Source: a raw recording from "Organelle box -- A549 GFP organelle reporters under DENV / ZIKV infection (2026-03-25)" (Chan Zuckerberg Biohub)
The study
Live A549 human lung adenocarcinoma cells, each well carrying one GFP-tagged organelle marker, were imaged in 3D every 6 h on a spinning-disk confocal in two uninfected wells, a Dengue-virus well and a Zika-virus well. The collection allows organelle markers and cell morphology to be compared across these conditions.

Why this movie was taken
It is one field of uninfected control well A2, one of 16 uninfected fields with this marker (wells A2 and B2); nine Dengue and nine Zika fields are the comparison. Left, grey: GFP-tagged H2BC21, a histone marking chromatin, as a maximum projection that may not span the cells' whole depth (gamma 0.7; brightest parts can saturate). Right, grey: label-free phase reconstructed from brightfield, one plane. Scale 0.353 µm per pixel. Only 3 frames, at 0, 6 and 12 h after the first; later frames had no cells in focus and were cut. Filming began a few hours after virus was added to the infected wells; no virus is stated for this well. Cells can move, divide or detach unseen between frames. No bleaching, drift or focus correction was added. The field was not chosen for what it shows and may be uneventful.

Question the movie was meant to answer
How do the number, position, shape and chromatin appearance of nuclei, and the outlines of the cells, compare between time points without infection?

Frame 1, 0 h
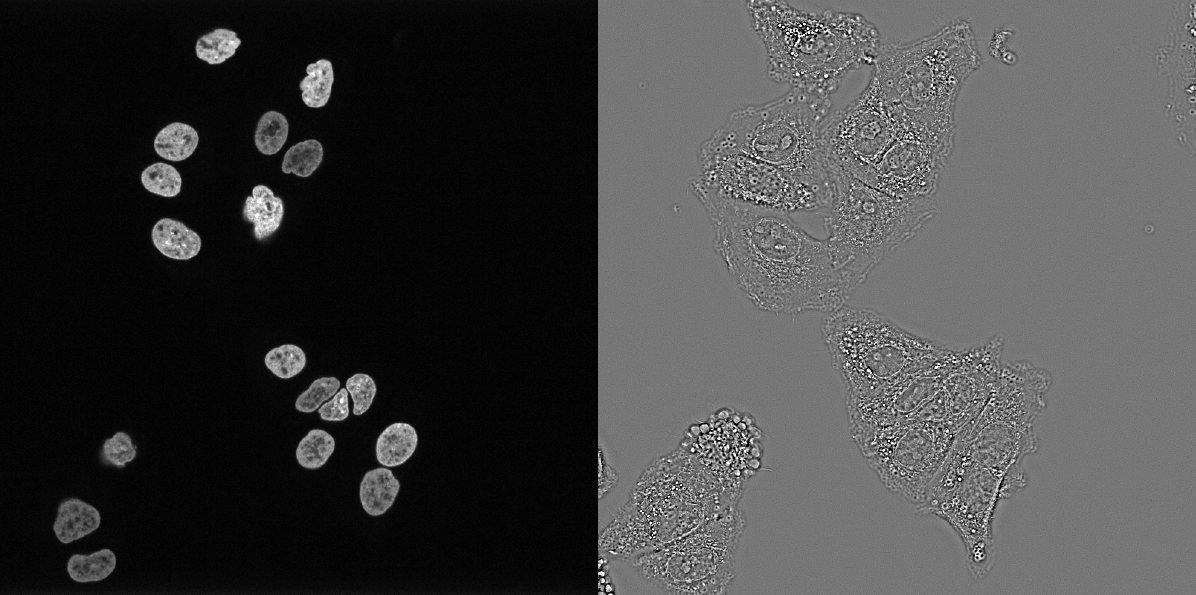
A549 cells are lung-derived epithelial cancer cells that spread on the substrate and grow as islands. H2BC21-GFP is built into nucleosomes alongside untagged H2B, so its signal reports where chromatin lies and how densely it is packed, while phase shows cell bodies and borders. Cycling cells copy their DNA in interphase, condense it into chromosomes and split it between two daughters. With no virus stated here, the field gives a baseline for how growth, movement and spontaneous death alter nuclei and cell outlines over 12 h, against which the Dengue and Zika wells can be judged.

About 18 nuclei are visible, and nearly all are in interphase: chromatin fills each one in a fine mesh with brighter dense foci, and it is excluded from dark holes that are probably mostly nucleoli. No metaphase plate or separating anaphase set is present. Most nuclei are smooth ovals, but two in the upper island are lobed and bright, and three in the lower island press together, either in crowded neighbours or in a multinucleate cell. Such irregularity is common in aneuploid cancer lines. Most cells are flat with thin margins, yet one at the lower-left group is covered in blebs over a small, slightly blurred nucleus. Its chromatin is neither fragmented nor collapsed and carries about as much signal as its flat neighbours' nuclei, so the blebs could mark early death, but equally a stressed cell or one respreading after mitosis.

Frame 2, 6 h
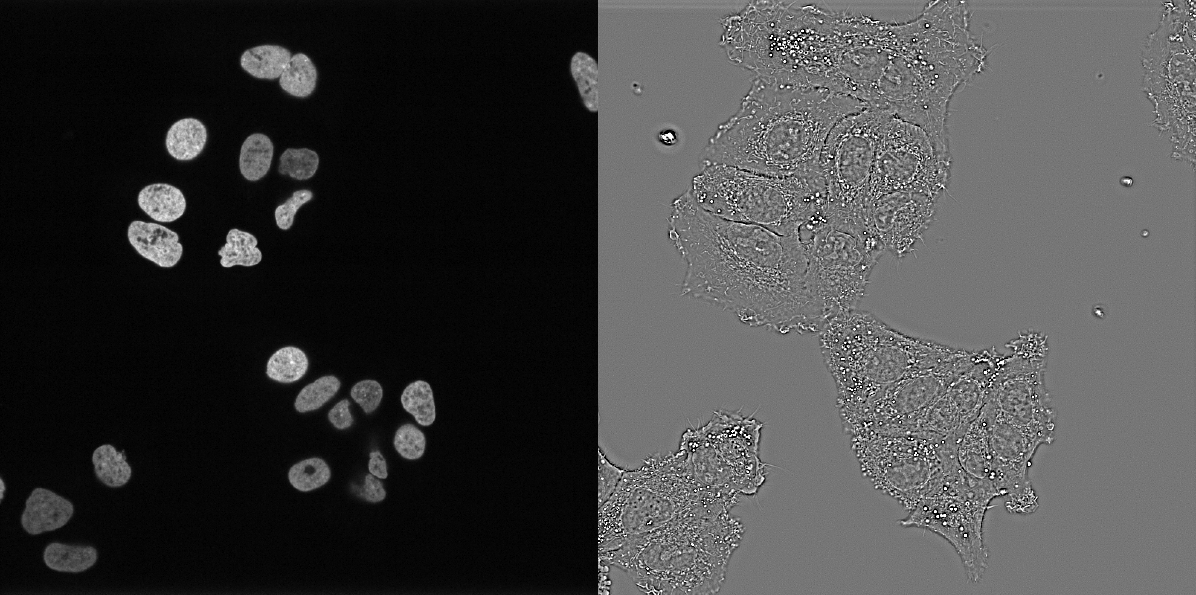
The uninfected cells have kept growing and spreading. The two main islands cover about a fifth more area, and nuclei clear of the field edges rise from 18 to about 21, with one more in the upper island and two more in the lower. No condensed chromosomes are caught, but positions suggest unseen divisions. In the lower island, a large nucleus near the tail appears replaced by two small ones, one blurred, and another large nucleus probably by two smaller ones along the outer edge. In the upper island, the bright lobed nucleus lies where a deeply folded and a narrow bent nucleus now sit, so it may have divided or split. Cell entry cannot be excluded.

The two close nuclei in the broad cell area at the top are probably not daughters. Two separate cells at 0 h each held one nucleus on either side of this place, and the gap between them has closed.

The cell that was blebbing has respread: a flattened cell with a ruffled margin and an interphase nucleus now occupies its place. This argues against ongoing apoptosis and fits recovery from stress or respreading after mitosis. Its nucleus is notched, with a small tuft of chromatin at the notch.

Chromatin looks more even in most nuclei, with less distinct holes, though phase still shows dense nucleolus-like bodies in several. Smaller shifts the same way occur at 6 h in other uninfected fields, so focus or projection may contribute.

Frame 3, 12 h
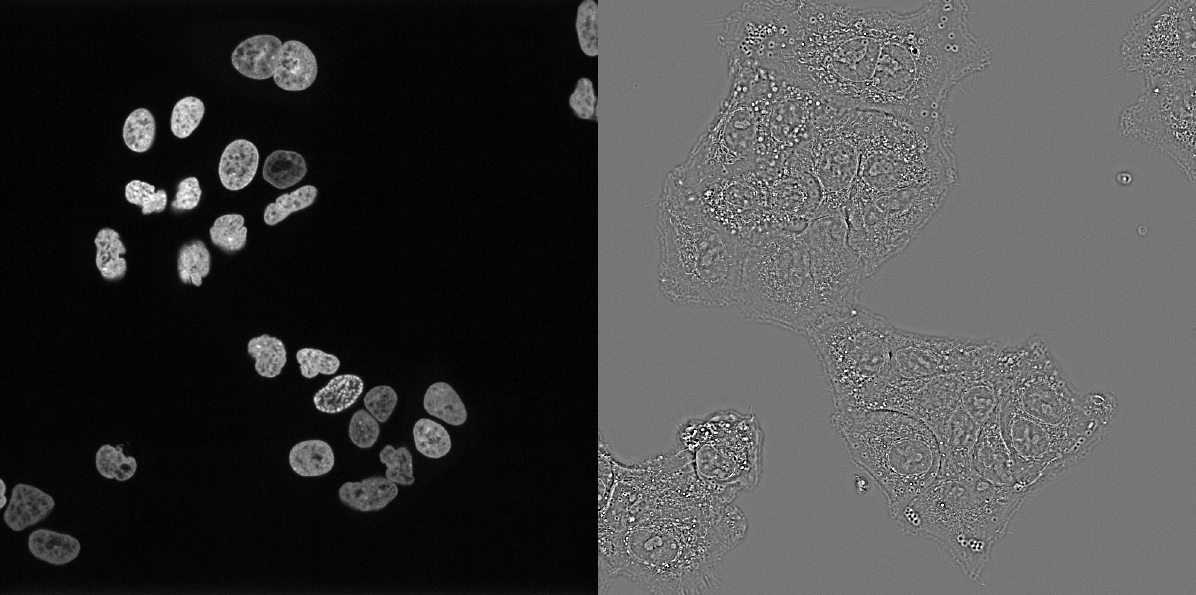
The uninfected cells are still proliferating: nuclei clear of the field edges rise from about 21 to 25. Four large, bright nuclei of the 6 h frame, three in the upper island and one in the lower, each appear to have been replaced by two smaller nuclei of similar brightness, so they probably divided unseen. The likeliest parents in the upper island are its three bright oval nuclei, including the largest, while the deeply folded nucleus probably stayed single and still shows a cleft. Its assignment is not certain, because three nuclei now lie where it and the largest oval were. Several presumed daughters are notched or lobed, as nuclei can be when re-forming after mitosis.

One oval nucleus in the lower island, with even chromatin at 6 h, now holds bright beads inside and along its rim. Its smooth outline and still-spread cell suggest early prophase condensation rather than apoptosis. The small nuclei near the tail have enlarged, as young daughters do.

Chromatin mesh and dark holes are distinct again in most nuclei, so the evenness at 6 h was temporary. The formerly blebbing cell in the lower-left group is still spread with a thin margin and no fringe of blebs, if somewhat more compact. Its nucleus is more deeply notched, keeps chromatin specks at the notch and now has a round hole, so the cell survives but its nucleus remains abnormal.

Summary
A549 cells package their DNA with histones, and H2BC21-GFP shows that chromatin passing to daughter nuclei. At 0 h about 18 nuclei away from the field edges lay in spread islands, nearly all in interphase; two bright nuclei were lobed and one cell was blebbing. By 6 h there were about 21, apparently after two divisions in the lower island and the division or splitting of a lobed nucleus in the upper one. The cells had spread to close most of the gaps within the upper island, and the blebbing cell had flattened. By 12 h there were about 25: four large, bright nuclei had each apparently been replaced by a smaller pair of similar brightness, and another nucleus had beaded chromatin suggesting early prophase. Mitosis itself was never caught, so division is inferred from nuclear positions, pairs and counts. The rise would correspond to doubling in roughly 25 h, near the 21 h between divisions measured in another A549 culture (PMC4964947), though the sample is small and migration could contribute. Growth was uneven: nuclei rose from 8 to 12 in the upper island and from 7 to 10 in the lower, but stayed at 3 in the lower-left group, where the once-blebbing cell survived, still spread, with an abnormal nucleus.

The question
The movie answers it partly. Comparing all three frames, nuclei increase (18, 21, 25) and rearrange within islands that persist. Most stay oval, but lobed or notched nuclei occur throughout and are most numerous at 12 h, after the inferred divisions. Chromatin is mostly meshed with dark holes; it looks more even in most nuclei at 6 h but is meshed again by 12 h, and other uninfected fields shift the same way less strongly, so this may be partly optical. One nucleus is beaded at 12 h. Cell outlines spread, the two main islands covering about a fifth more area at 6 h and slightly more again at 12 h, and one cell goes from blebbed to flat and stays spread. Irregular nuclei and blebbing therefore cannot by themselves indicate infection. Six-hour gaps, one phase plane and a single field leave lineages, mitotic timing and typical rates unresolved.

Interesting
1. Four of the five brightest nuclei at 6 h appear to have divided by 12 h. Brightness may partly report replicated, G2 chromatin, or simply high expression of the tagged histone. Confidence is low to moderate, because the other bright nucleus, deeply folded, probably remained single. Imaging every 10 minutes with a FUCCI cell-cycle reporter and integrated GFP would test it.

2. Two touching nuclei share a broad cell area at the top at 6 and 12 h, with no clear border between them, and both enlarge. At 0 h two separate cells flanked this place, each with one nucleus, so they are more likely neighbours that moved together, overlapping or possibly fused, than sisters left by failed cytokinesis. Confidence is moderate for the origin and low for fusion. A membrane dye in 3D, with frames between 0 and 6 h, would decide.

3. The once-blebbing cell's nucleus is notched at 6 h, with a tuft of chromatin at the notch; by 12 h the notch is deeper, specks remain beside it and a round hole has appeared. This could be nuclear damage with micronuclei, following faulty mitosis or stress, or a vacuole indenting the nucleus; a nucleolus is another possible cause of the hole. Confidence is moderate for the abnormality and low for its cause. Lamin and cGAS reporters with a caspase dye would separate rupture from apoptosis.

